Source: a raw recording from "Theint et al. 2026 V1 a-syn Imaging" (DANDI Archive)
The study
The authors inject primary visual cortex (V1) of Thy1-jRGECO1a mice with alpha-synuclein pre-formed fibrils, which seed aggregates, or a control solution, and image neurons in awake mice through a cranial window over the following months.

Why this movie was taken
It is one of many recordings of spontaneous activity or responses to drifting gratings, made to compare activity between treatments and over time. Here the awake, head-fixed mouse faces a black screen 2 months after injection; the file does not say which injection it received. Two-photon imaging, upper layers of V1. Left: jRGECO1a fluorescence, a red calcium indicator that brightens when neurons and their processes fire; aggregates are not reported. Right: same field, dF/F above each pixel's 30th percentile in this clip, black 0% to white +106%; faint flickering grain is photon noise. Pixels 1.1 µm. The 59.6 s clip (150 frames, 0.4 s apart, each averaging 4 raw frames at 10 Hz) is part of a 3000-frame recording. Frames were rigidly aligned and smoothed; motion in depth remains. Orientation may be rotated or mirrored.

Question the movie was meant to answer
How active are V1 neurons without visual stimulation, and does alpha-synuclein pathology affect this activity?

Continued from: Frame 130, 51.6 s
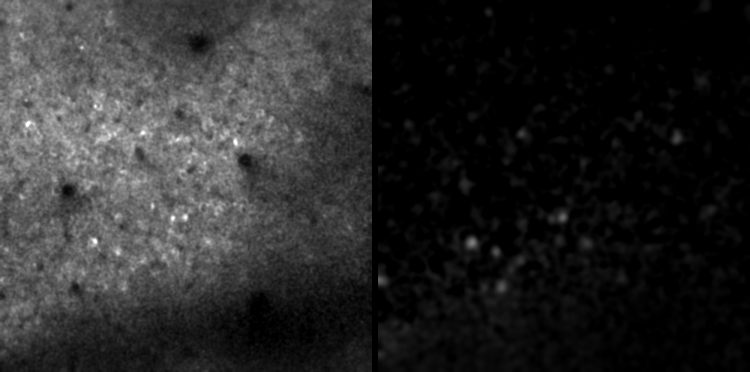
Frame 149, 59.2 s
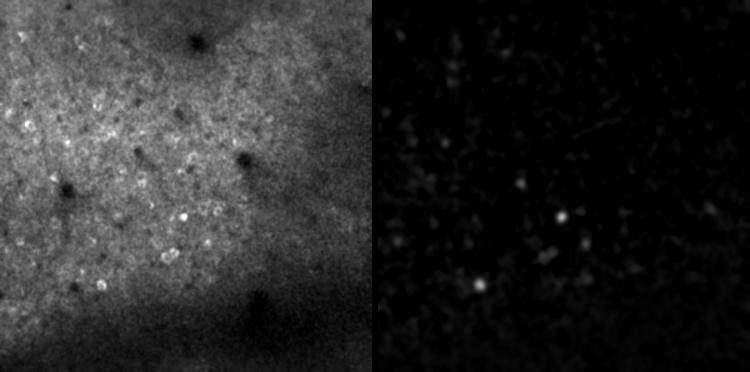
The network re-engages weakly several times and is left with sparse firing led by a few recurrent neurons. Neuropil jRGECO1a lifts broadly by 52.8 s, wanes through 55.2 s, dips to near its lowest at 56.4 s, rises again briefly at 57.2 s and is quiet from 58.0 to 59.2 s.

A central neuron, probably the one followed earlier, fires in bouts. It strengthens from 51.6 s to a peak at 54.0 s, falls, flares at 55.6 s, is nearly silent at 56.4-56.8 s, and is bright again from 57.2 s through 59.2 s. Two of these bouts begin in the same 0.4 s as a neuropil rise and then outlast it, so shared input probably starts them and the cell's own excitability, or input of its own, prolongs them. Its close neighbour rises at the start of each bout but fades sooner, so common input probably reaches both.

A cell near the vessel shadow is raised at 58.0 s and stronger at 59.2 s, suggesting continued spiking. One side cell flares at 57.6-58.0 s and returns near baseline by 59.2 s; its ring stays in focus, so this is probably real firing. Whether pathology shaped this firing remains unknown without treatment comparisons.

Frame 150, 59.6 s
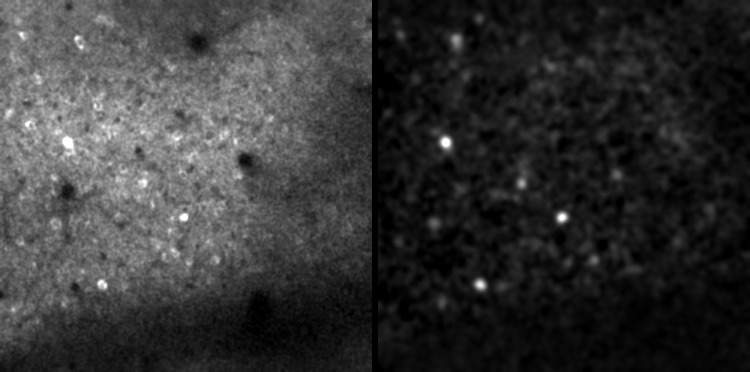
The network re-engages within 0.4 s just as the clip ends: the neuropil's jRGECO1a signal rises modestly across most of the tissue from near baseline, so shared synaptic input has probably returned. As before, only a few neurons respond strongly. One soma to the side, only faintly raised at 59.2 s, jumps to the strongest level, and its cytoplasm now fills in brightly in raw fluorescence. It was already visible there, so this is probably a burst of spikes.

The central cell, active before the shared rise, strengthens further, while the cell near the vessel shadow stays bright. Common input probably adds to their ongoing firing. A weaker cell between them also persists, and an upper-edge soma emerges.

Meanwhile, a pair of large rings below the central cell vanishes in raw fluorescence along with its weak signal, so depth motion may explain that loss and part of the upper-edge rise. The clip stops before showing whether this event grows or fades.

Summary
Excitatory neurons in visual cortex fire sparsely without a visual stimulus, riding on synaptic input that rises and falls across the local network. Spikes admit calcium, which jRGECO1a reports in somata and, pooled from many dendrites and axons, in neuropil. Over the minute, the network alternated between near silence (14.4, 23.6, 43.6, 56.4 s) and shared rises lasting from under a second to a few seconds (0.8, 8.8, 15.2, 27.2–27.6, 31.2, 36.8, 39.6, 44.4, 49.2, 59.6 s). Each rise strongly engaged only a minority of cells, up to about a dozen. Some began within 0.4 s, as at 15.2 s, while the 39.6 s event built up over more than a second. Neuropil usually fell first, and selected somata outlasted it, as at 28.0 s. Some cells returned in later events, notably a central neuron from 42.0 s onward. Recurrent excitation, arousal or movement may drive these swings, although none was measured. The three largest depth shifts of the tissue, at 27.2, 36.8 and 39.6 s, coincide with shared rises, so the mouse may have moved then. From 36.8 to 41.2 s the plane was displaced, which makes the turnover of cells there unreliable; the neuropil rose and fell within one plane, so its swings are not simply focus changes.

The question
The movie answers the first part partly and the second not at all. V1 neurons are active in front of a black screen, but sparsely: the 0.0 and 16.8 s frames show only a few raised somata, whereas 27.6 s shows about a dozen. Most neurons stay near baseline at any moment. Exact rates cannot be given, because spikes were not counted, cells move in and out of focus, and the per-pixel baseline can hide steady firing. The effect of alpha-synuclein pathology remains open: treatment is unknown and aggregates are not shown. Three other spontaneous clips, one from this mouse and two from other mice, show neuropil swings of similar size, but none is labelled by treatment, so there is still no control.

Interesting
1. A central neuron stays raised from 44.4 to 51.2 s and returns in bouts to 59.6 s. From 42.0 s on, most of its bouts (42.0, 44.4, 52.8, 57.2 s) start with a neuropil rise and outlast it. It is probably highly excitable and well coupled to the network. Layer 2/3 neurons in somatosensory cortex were hyperactive nine months after fibril seeding in the striatum (PMC8643497), but linking this cell to pathology is speculative. I am fairly confident of repeated firing. Tracking it across sessions and relating activity to nearby aggregates would test this.

2. One cell beside a vessel is raised mostly when the neuropil is quiet (17.6, 21.2, 26.4–26.8, 43.2, 56.0–56.4 s). It may be weakly coupled to the network, or inhibited during shared rises. A cell beside another vessel, raised at 24.8–25.6 s, does not share this pattern over the clip. Confidence is low because focus differs slightly between quiet and active moments. Correlating each cell with the population across all 3000 frames, using volumetric imaging, would test this.

3. Two cells strongly active at 27.6 s are strongly active again at 49.2 s, and both also at 8.8 s, so part of an ensemble may recur. By contrast, the almost complete change of strong cells between 36.8 and 40.4 s is poor evidence for different ensembles, because the tissue changed depth at 39.6 s. Confidence is moderate at best. Multi-plane imaging with pupil and running records, compared with shuffled data, could separate ensembles, arousal and movement; running alone may explain little, since V1 excitatory neurons were largely unresponsive to it in darkness (PMC5030095).

